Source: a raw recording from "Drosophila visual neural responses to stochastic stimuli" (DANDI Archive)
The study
The authors altered ion channel expression in single cell types of the Drosophila motion-detection circuit and imaged neurons in the optic lobe of living flies viewing visual stimuli, to ask how the timing of excitatory and inhibitory inputs relates to the speed tuning of motion detection. T4 (light edges) and T5 (dark edges) are direction-selective; Mi1 is an excitatory input to T4.

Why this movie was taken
It is one of many recordings collected to compare manipulated and control flies. This female is, going by its label (T4T5_GC6f_Mi1), a genetic control: Mi1 driver with no manipulation. T4 and T5 express GCaMP6f, which brightens as calcium rises; two-photon excitation was at 930 nm. Left panel: fluorescence at one fixed contrast. Right panel: dF/F against each pixel's 25th percentile in this clip, from -40.5% (black) to +402.9% (white), dim pixels damped. The clip is the first 780 of 7293 raw frames, 4 averaged per frame (about 0.31 s each at the stated 13 Hz; the series header says 3 Hz, taken to be an error), 0 to 59.69 s. What was shown to the fly, and when, is not stored. Scale unknown. Stored frames appear already motion-corrected, so jumps and black margins may occur; bleaching is uncorrected. Horizontal stripes or uniform flicker are probably stray stimulus light. Images are smoothed by 1 px, may be rotated or mirrored, and no structures are labelled.

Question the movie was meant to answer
Does calcium in T4 and T5 neurons of this control fly change during the visual session and, if so, where and when?

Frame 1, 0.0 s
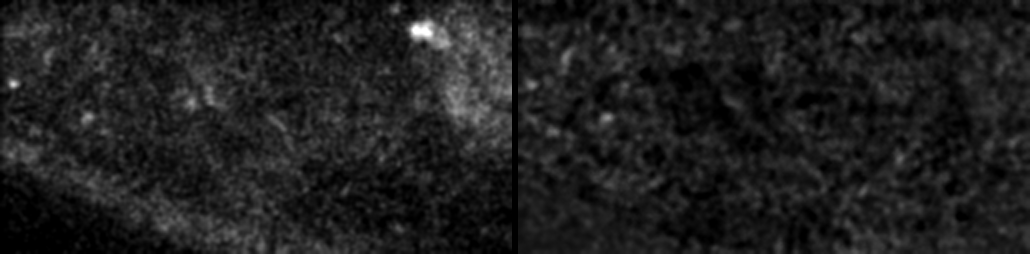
T4 and T5 neurons are resting at low calcium as the clip opens: GCaMP6f glows faintly across the labelled tissue, and dF/F is near baseline almost everywhere, with only pixel-scale noise and a few small, slightly raised spots that could be single active terminals or noise. T4 dendrites in the medulla collect signals about light edges, with Mi1 supplying fast cholinergic excitation and other neurons giving offset excitation and inhibition; T5 dendrites do the equivalent for dark edges in the lobula. Each cell compares inputs from neighbouring points of the eye, so it depolarises mainly to one direction of motion, and calcium enters through voltage-gated channels. T4 cells join medulla layer 10, and T5 cells the posterior lobula layer, to four direction-tuned layers of the lobula plate [PMC7069908]. Nothing is labelled here, but other control flies show a similar layout, which makes the broad, weakly speckled field probably lobula plate and its fibres, the faint band along the dark margin probably a layer of dendrites, and the diffuse patch beside the brightest spot probably cell bodies. The intense spot has high fluorescence but little dF/F, so it probably reflects dense indicator or autofluorescence rather than a response. With Mi1's channels unmanipulated, this fly should show the normal timing of the circuit, and the test is whether terminals brighten together, by layer, or singly as stimuli pass.

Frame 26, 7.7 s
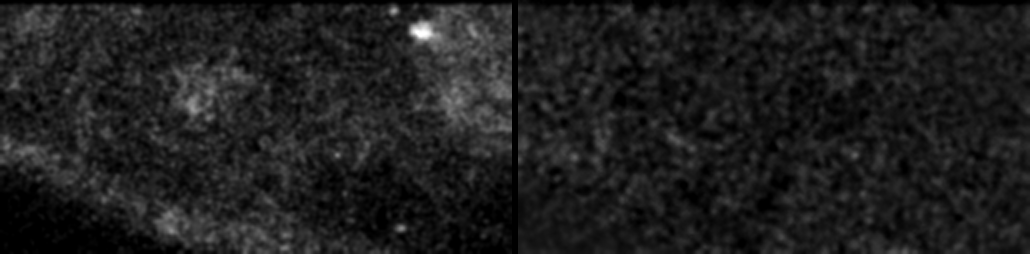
T4 and T5 neurons show no clear, widespread calcium response over these 7.7 s, and what changes is weak and local. A small spot already raised at the start stays up for a second or two and fades by 3.7 s, so it was not mere pixel noise as I allowed earlier; it may be one terminal or neurite losing calcium. The tissue along part of the dark margin rises slightly in dF/F from about 1.2 s, peaks near 2.5 to 3.7 s, then returns to baseline by 7.7 s.

GCaMP6f usually decays within about a second, so a rise this long would need continuing or repeated excitation. A small tissue shift across that steep edge could mimic it, and the black strip at the top shows that the image was shifted. The brighter cluster in the middle of the neuropil has little dF/F, so it probably reflects indicator density or focus, not activity.

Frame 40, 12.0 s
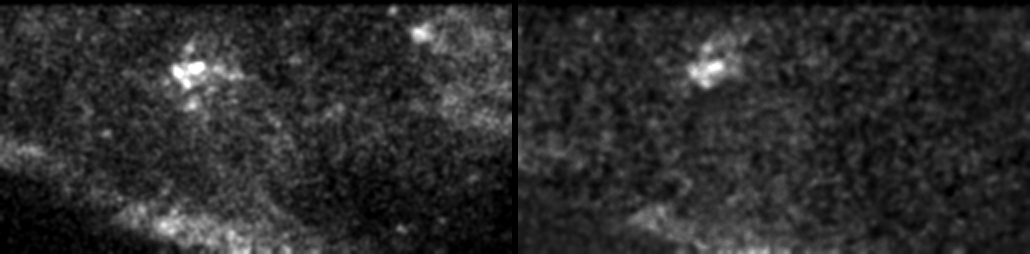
T4 and T5 neurons now respond clearly, with groups of neurites raising calcium in turn rather than together. The near end of the margin, away from the bright landmark, rises from about 9.2 s and peaks near 10.2 s, alongside faint thin processes nearby. A second sequence then starts on the landmark's side. Thin parallel fibres there and a chain of small neurites beside the dark gap light up at 10.5 to 10.8 s, an intense deep spot at 11.1 s, and a broad patch of central neuropil by 11.4 s, with thin, straight neurites, probably axons or linking fibres, running toward the margin. The landmark's end of the margin peaks at 11.7 s. By 12.0 s margin activity has begun to spread toward the near end, and the central cluster brightens sharply.

Fibres, deep neurites and margin all start on the same side, as expected if a moving edge crosses retinotopically arranged cells, but the stimulus is unknown. The earlier near-end response falls outside that order and may have another cause. The groups switch within a frame or two while the bright landmark stays in place, so sideways movement is an unlikely cause, though its dimming leaves room for a slight focus change. The central cluster, which I attributed to indicator density or focus, evidently contains responsive neurites.

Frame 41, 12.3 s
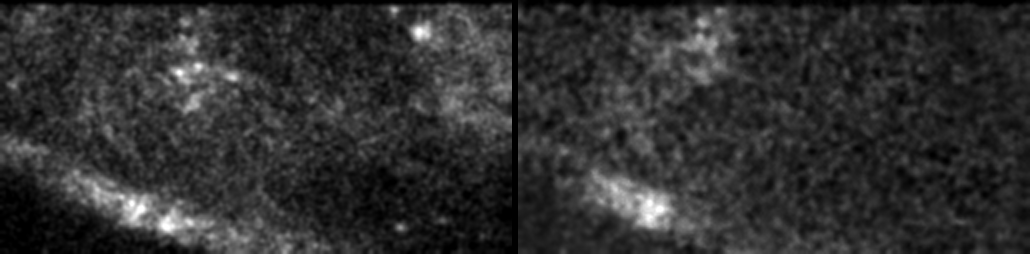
T4 and T5 activity passes from one group of neurites to the next within a single 0.31 s frame. The stretch of margin toward the landmark that was active at 12.0 s drops back as the adjoining stretch brightens strongly, in dF/F and in raw fluorescence alike. The central cluster loses about half of its response over the same step, leaving a weaker patch that extends away from the margin.

A fall this quick is compatible with GCaMP6f decay once excitation ends, so the drive to those cells was probably brief. Neighbouring points along a T4/T5 layer represent neighbouring points of the visual field, and the margin's response has been moving away from the landmark's end since 11.7 s, so the handover fits an edge sweeping across the eye. Unrelated local stimuli exciting adjacent cells by chance are less likely over three successive steps. The intense landmark keeps its position, arguing against sideways drift along the margin, though a slight focus change could contribute. The several small bright spots within the active stretch may be separate terminals or neurites.

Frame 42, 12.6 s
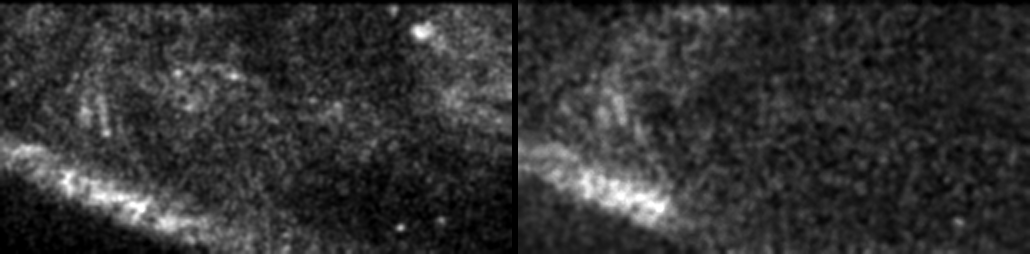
T4 and T5 neurons are now active along a longer stretch of the margin: the cells that lit up at 12.3 s keep their calcium high while neighbours on one side, toward the near end of the band, join them. Two or three thin, parallel neurites lying just inside the margin also brighten, in raw fluorescence and dF/F, while the central neuropil loses most of its remaining response.

One-sided recruitment fits an edge moving on across the eye and exciting successive columns, with the earlier cells still bright because they are still driven or because GCaMP6f outlasts their input. A wider stimulus reaching cells with different delays would look similar. The neurites point toward the active band, so they are probably axons or linking fibres of columnar cells, though their connection to it cannot be traced. The bright landmark has not moved, and opposite changes in margin and centre argue against a uniform light artefact.

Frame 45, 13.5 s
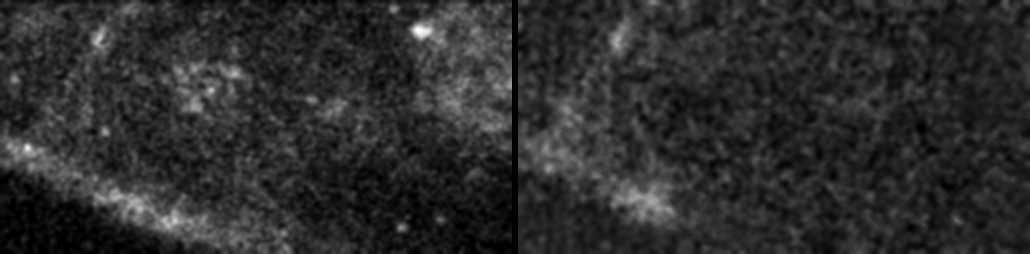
T4 and T5 neurons along the margin are losing calcium, but not all at the same time. The near end of the active stretch first brightens further at 12.9 s while the strongest part dims. The middle then fades by 13.2 s, and by 13.5 s a modest patch remains at the far end with a weaker one at the near end. A fall over roughly a second fits GCaMP6f decay after the drive stops.

The late rise at the near end supports activity moving that way, but the lingering far end does not fit one simple sweep; those cells probably started with more calcium or received further input.

The parallel neurites have faded, while other thin processes brighten in turn: one reaching toward the near end by 12.9 s, then a short segment deeper in the neuropil, still raised at 13.5 s. They may be axons of different columnar cells, though a slight focus change could alter which segments are seen.

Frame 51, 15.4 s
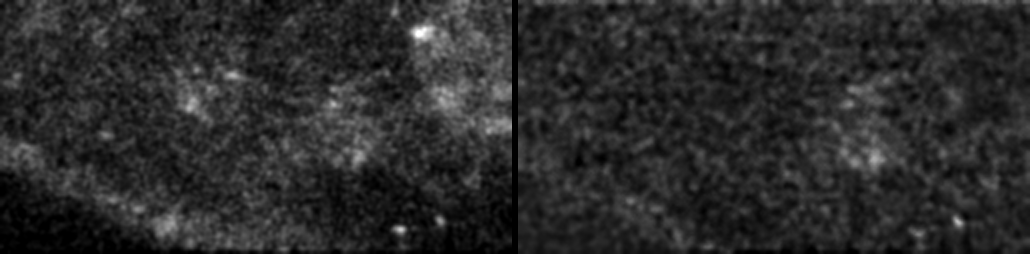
T4 and T5 neurons along the margin return toward resting calcium at different rates, while a separate group deeper in the neuropil becomes active. The far-end patch declines steadily. The near end instead holds its calcium almost level from 13.8 to 14.8 s and falls only by 15.4 s, when little remains. A plateau is not GCaMP6f decay alone, so the near-end cells probably kept receiving input. The short deep neurite also dims at 13.8 s, brightens again at 14.2 to 14.5 s, and fades by 15.4 s, which suggests a second bout of drive.

The new response builds from about 14.2 s between the central cluster and the bright landmark. It is clear at 15.1 s and by 15.4 s is stronger and spreads toward the dark gap, in raw fluorescence and dF/F, with brighter points that may be single terminals or neurites. The central cluster stays near baseline, so the drive is local. A new stimulus position or direction could recruit these cells, but the stimulus is unknown.

A small tissue or focus shift at 15.4 s may exaggerate the margin's last drop and the isolated spots in the dark gap, but the patch was rising before it.

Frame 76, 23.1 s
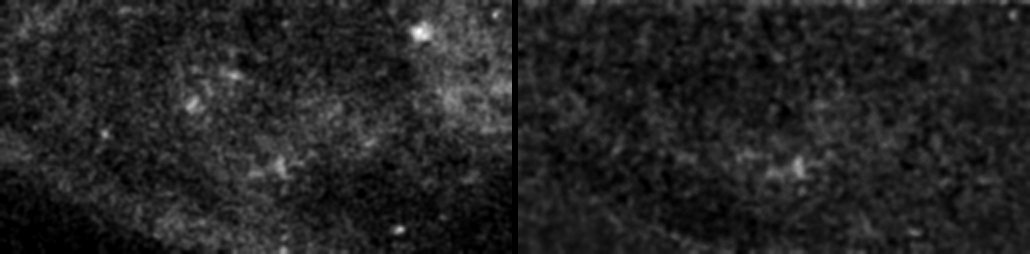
T4 and T5 neurons in the patch between the central cluster and the landmark are driven again, fall quiet, and then a different small group becomes active. The patch weakens by 16.6 s but is stronger and more compact at 17.8 s, with an intense point at its edge that may be a single terminal or neurite. GCaMP6f decay alone cannot produce that rebound, so these cells probably received a second bout of excitation. A thin, bent neurite running toward the dark gap brightens with them; it could be an axon of a cell in the same group, but no connection is visible.

The patch drops to less than half its peak by 19.1 s and is at rest by 20.6 s; dF/F shows no organised response then or at 21.8 s, so drive was weak or absent at those moments. At 23.1 s a short, irregular neurite segment near the earlier bend brightens in raw fluorescence and dF/F, while the old patch stays near baseline. A new stimulus position or direction could recruit it, though a slight focus change might contribute.

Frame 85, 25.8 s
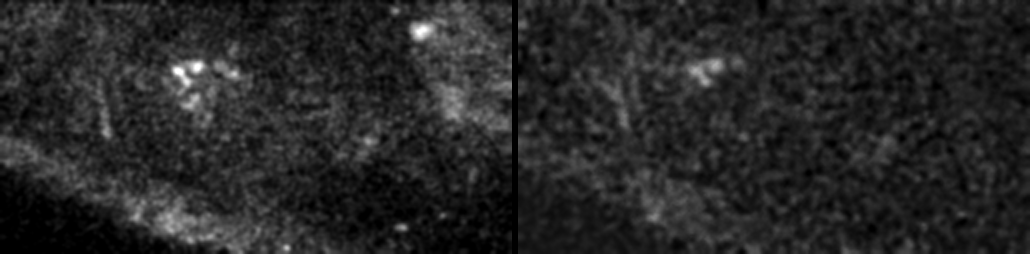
T4 and T5 activity moves from the deep neurites to the central cluster and margin, and the cluster then stays active. At 23.4 s the group around the short deep segment recruits neighbours toward the cluster. By 24.0 s that group is quiet, while the cluster, thin processes leading away from it and a stretch of margin have raised calcium. This is the order seen at 11.1 to 12.3 s, and the same deep neurites take part, so another edge moving the same way is likely. The margin's peak is now only about a third as large, so this stimulus drives the margin cells weakly; it could be of the opposite contrast, but the stimulus is unknown.

The margin falls to less than half its peak by 24.9 s, whereas a compact set of spots in the cluster brightens further and stays bright through 25.8 s. GCaMP6f decay alone should not last that long, so these neurites, perhaps terminals, probably receive continuing input. At 25.8 s the margin rises modestly again, and a straight neurite pointing toward it brightens; it could be an axon of a cell in that group. A bright dot already marked its end at 23.1 s, so a slight focus change may have brought more of its length into view and sharpened the cluster.

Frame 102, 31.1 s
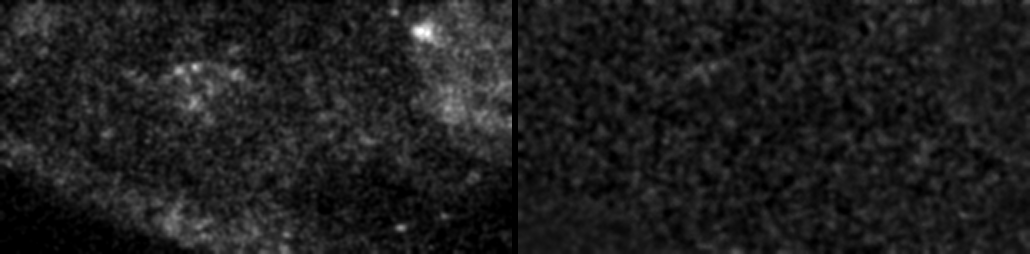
T4 and T5 neurons finish this bout of activity and return to near-resting calcium. The margin first rises further, with more of its length raised at 26.8 s than at 25.8 s, then declines through 27.7 and 28.3 s and is close to baseline by 29.2 s. The central cluster is strongest at about 26.5 s, weakens through 27.7 and 28.3 s and is low at 28.9 s. A few of its spots then brighten briefly and alone at about 30.5 s before fading by 31.1 s. The straight neurite near the margin follows a similar course to the margin, fading to a dot at its end by 30.2 s.

The cluster was active for roughly four to five seconds, which supports continuing or repeated input rather than slow GCaMP6f decay. The near-simultaneous decline of cluster, neurite and margin suggests that a shared drive ended, perhaps a stimulus stopping or changing, though timing alone cannot show that they belong to the same cells; the cluster's later flicker shows that it can also be driven separately. The spots keep their arrangement as they dim and the landmark stays bright, so falling calcium is likelier than defocus. At 31.1 s no organised response remains.

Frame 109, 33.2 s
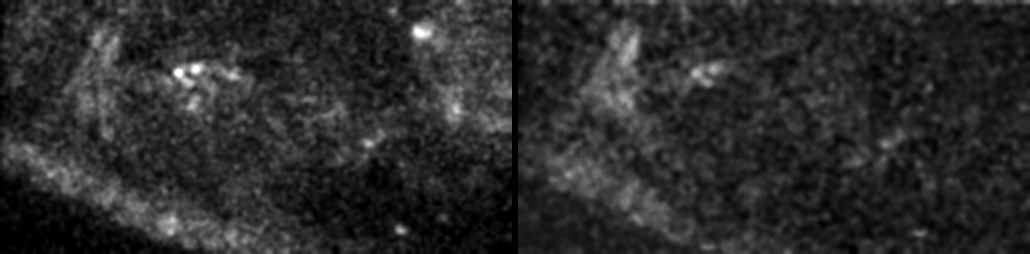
T4 and T5 neurons stay near resting calcium for about a second, then begin a new bout that recruits separate groups in turn. A small patch deep in the neuropil, beside the dark gap, rises faintly at 32.0 s and is clearer at 32.6 s, when a middle stretch of margin also begins to brighten. By 32.9 s the central cluster's spots and thin neurites on its far side from the landmark are active. By 33.2 s those neurites form a bright, fan-like bundle and the margin response has spread toward their side, while the deep patch has shrunk to a short segment.

The fan probably contains axons or linking fibres of columnar cells, several driven together. The staggered onsets would fit an edge crossing successive columns, or one stimulus reaching cells with different delays. Tissue around the landmark dims as the cluster sharpens, so a slight focus change may contribute, but the fan's and margin's growth over successive frames favours rising calcium.

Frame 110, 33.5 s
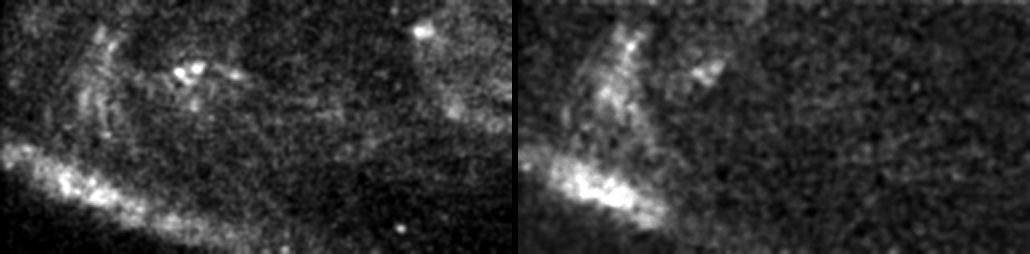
T4 and T5 neurons along the margin are now strongly driven. Calcium across the stretch facing the fan, only modestly raised at 33.2 s, jumps within one 0.31 s frame, in raw fluorescence and dF/F alike. GCaMP6f rises quickly enough to report such a step, so many neighbouring cells were probably excited almost together. The brightest points within the stretch may be separate terminals or neurites.

The fan, already active, brightens further in its part nearer the margin, and faint strands now extend across the gap toward the active stretch. This strengthens the guess that these fibres belong to columnar cells serving that stretch, though no continuous connection can be traced. The central cluster stays moderately raised, while the short deep segment falls to near baseline, so drive has ended there as it peaks elsewhere. A moving edge could produce this handover, but the stimulus is unknown. The landmark and margin edge hold their positions, so tissue shift is an unlikely cause.

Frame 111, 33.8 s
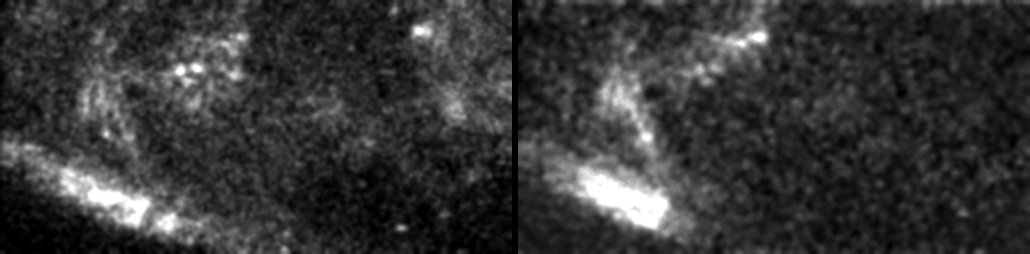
T4 and T5 neurons along the margin raise calcium further, and the active stretch grows mainly toward the landmark's side. There it ends abruptly, while the opposite flank weakens slightly. In raw fluorescence the brightest point moves the same way, so new cells are being recruited. Much of the stretch now reaches the top of the dF/F scale, so its true peak is hidden.

The fan shifts in the same direction: its outermost fibres fade, while a thin strand with a bright bead, possibly a varicosity, runs toward the newly recruited margin cells. The cluster's activity also extends into a beaded neurite ending in an intense point on that side. Such parallel shifts support related retinotopic positions in the three groups, and a moving edge could drive them, but the stimulus is unknown and shared fibres cannot be traced. The landmark holds its position, though a slight focus change may have sharpened the thin neurites.

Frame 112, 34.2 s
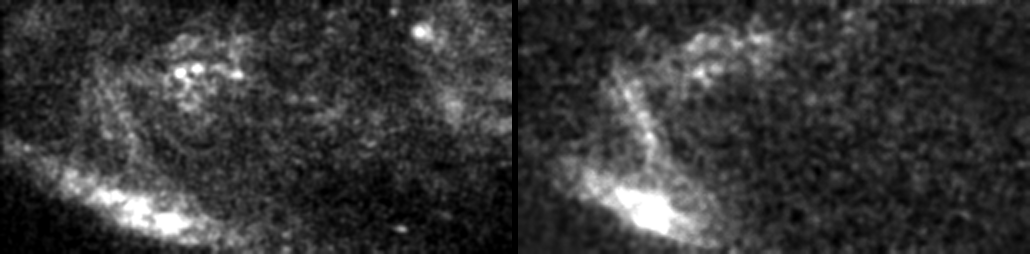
T4 and T5 activity keeps travelling along the margin toward the landmark's side, now with a clear trailing edge. Cells at the rear of the stretch, which were at the top of the dF/F scale at 33.8 s, fall to a moderate level, while the brightest point in raw fluorescence moves forward and weaker calcium spreads beyond the previously abrupt front. Recruitment ahead with decay behind fits an edge crossing successive columns better than one broad stimulus, although graded delays could look similar.

The fan narrows in step: its outer fibres fade, leaving mainly the beaded strand, whose bead stays in place while its active length extends almost to the margin. This strengthens the case that it is an axon or linking fibre serving those cells, without proving continuity. In the cluster, the intense end point weakens as activity becomes more evenly spread among neighbouring neurites. The landmark barely moves, so tissue drift cannot readily explain the handover, though a slight focus change may affect the thin strands.

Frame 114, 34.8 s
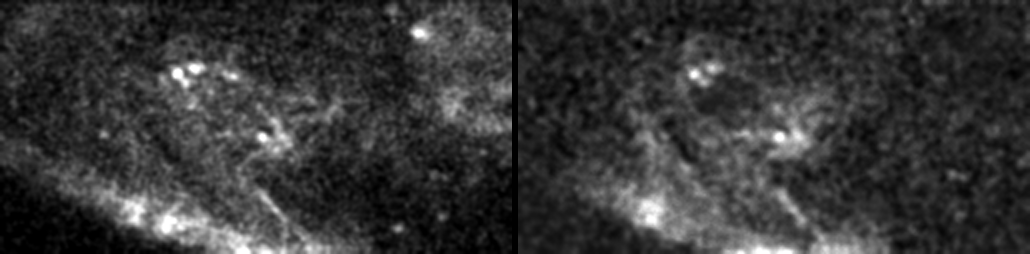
T4 and T5 activity moves onward in all three regions, strengthening the case for a moving edge crossing retinotopic columns. Along the margin, calcium appears farther toward the landmark's side at 34.5 s and is strong there by 34.8 s, where the tissue runs out of view. The earlier peak shrinks to a modest patch, a decline that fits GCaMP6f decay after brief drive.

The beaded strand weakens at 34.5 s and is almost gone by 34.8 s, as a new straight neurite lights up ahead of it, pointing toward the new front; it may be an axon serving those columns. Deeper, neurites between the central cluster and the dark gap rise faintly at 34.5 s and are clear at 34.8 s, with one intense point that may be a terminal.

Three spots in the cluster instead brighten at 34.5 s and only partly fade, so some cells there probably receive later or longer input. The landmark smears briefly at 34.5 s, so slight motion or refocusing may affect the thin neurites, but not easily this coordinated advance.

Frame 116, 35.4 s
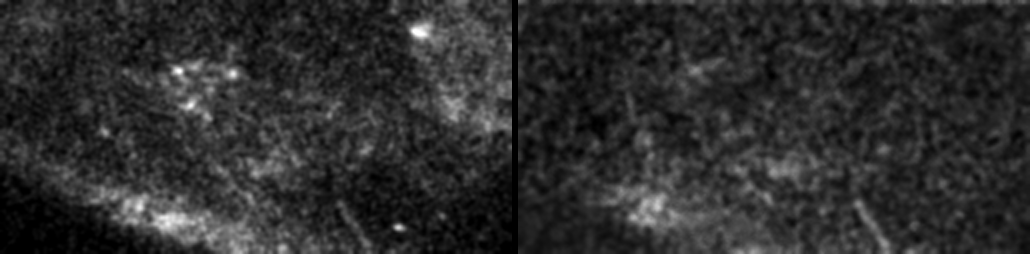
T4 and T5 neurons are coming down from this bout, while the last recruitment still advances in the same direction. The straight neurite that was active at 34.8 s fades by 35.1 s, and another, roughly parallel one lights up farther along and stays active at 35.4 s. It is the third such fibre to brighten in order, which fits axons or linking fibres of successive columns excited by a passing edge. The whole order is the reverse of that at 10.8 to 12.9 s: then far fibres and deep neurites came first and the fan and near margin last; now the fan and near margin led, from 33.5 s, and the far fibre comes last. This fits two edges moving in roughly opposite directions across the same retinotopic map.

In the deep group, the intense point dims as a different one brightens closer to the dark gap at 35.1 s, then goes quiet by 35.4 s, leaving a weak patch. Such brief signals suggest that each terminal or neurite is driven only shortly.

Calcium at the margin front drops sharply near the limit of view, but the earlier peak keeps a modest response, perhaps from GCaMP6f decay plus weak continuing input. The cluster falls to about a quarter of its 34.5 s peak; an altered pattern of spots suggests a slight focus change, which could also affect the thin neurites.

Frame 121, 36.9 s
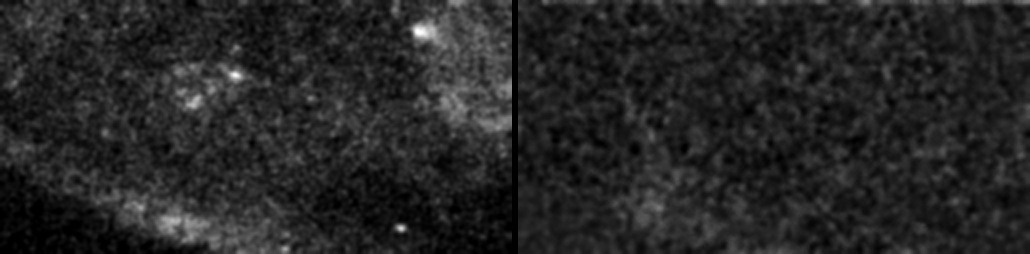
T4 and T5 neurons return toward resting calcium, but the fibres and the margin do so at different rates. The straight neurite that was still active at 35.4 s is gone by 35.7 s, and the deep patch has almost vanished by 36.0 s, as expected for GCaMP6f decay after brief drive. The lingering margin patch instead stays raised, with a faint thin process reaching toward it. It weakens steadily to 36.6 s and then levels off, so that at 36.9 s it still holds about a sixth of its peak dF/F.

That tail lasts about three seconds after this region's peak and lies in the same stretch of margin that lingered at 13.5 to 15.1 s. It may reflect weak continuing input to these particular cells, or slower calcium clearance after a large load; the levelling-off favours some continuing input, but the movie cannot separate these. No further recruitment appears, so whatever drove the advance has probably left these columns or stopped. The cluster's spots persist only in raw fluorescence, consistent with dense indicator at rest.

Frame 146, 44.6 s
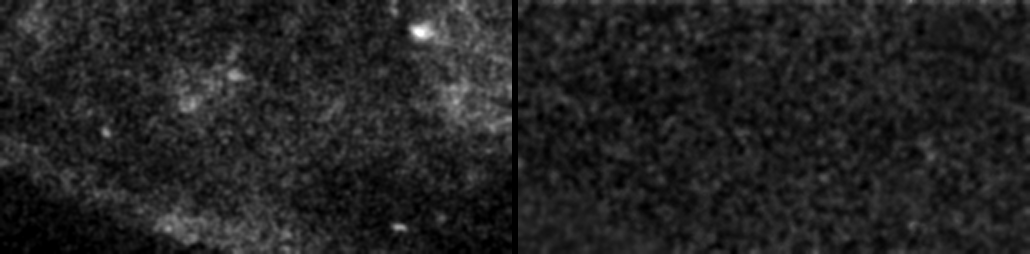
T4 and T5 neurons are almost quiet by 38.2 s, then one small group near the margin becomes active again and stays active without travelling. Calcium climbs from about 38.8 s in the margin patch that had lingered after the last bout, with a weaker extension along the edge, and then in a thin neurite running from near the central cluster toward it. A weaker patch between the cluster and the landmark also rises, strongest near 40.0 s. Patch and neurite stay raised through 42.2 s, with the patch almost level from 40.0 s; they weaken from 42.5 s and are at baseline by 44.6 s.

GCaMP6f decay cannot sustain this for more than three seconds, and the patch does not return to rest in between, so these cells probably receive continuing or closely repeated input. A stationary or locally flickering stimulus could do this, but the stimulus is unknown, and drive from within the brain is also possible. At 42.2 s the neurite is traceable almost to the patch, and the two rise and fall together, which strengthens the guess that such fibres serve margin columns. Dimming and blurring of the cluster at 44.6 s suggest a slight focus change that may exaggerate the final drop, but the response was already fading.

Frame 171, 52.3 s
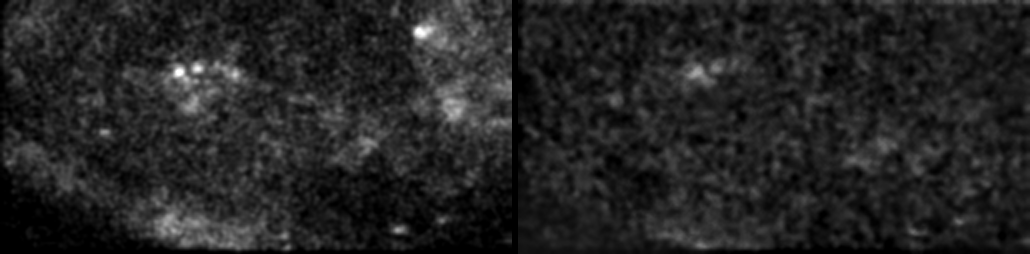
T4 and T5 neurons stay at rest until 45.8 s, then activity crosses the central neuropil in quick steps. At 46.2 s a short neurite on the far side of the cluster from the landmark and two spots on its landmark side brighten. At 46.5 s those spots peak, the neurite extends into a long curved fibre passing the cluster, and the landmark's end of the margin rises weakly. The brightest point then moves to the next neurites toward the dark gap at 46.8 s, and by 47.1 s a group of spots between the cluster and the gap has high calcium in raw fluorescence and dF/F. That group fades by 47.7 s.

This steady travel, from cluster to gap in about a second, repeats the direction of the deep groups near 34 to 35 s and fits another edge crossing columns the same way. The margin, strongly driven then, barely responds now, so the stimulus probably differs, perhaps in contrast.

From about 48.3 s a short segment farther toward the landmark's side becomes active, peaks near 49.8 s and remains modestly raised to 52.3 s without moving on. The cluster's spots stay raised from 47.1 to 52.3 s. Both outlast GCaMP6f decay, so they probably need continuing or repeated input, though the spots also sharpened and refocusing may contribute. A straight neurite beyond the cluster brightens separately at 49.8 s.

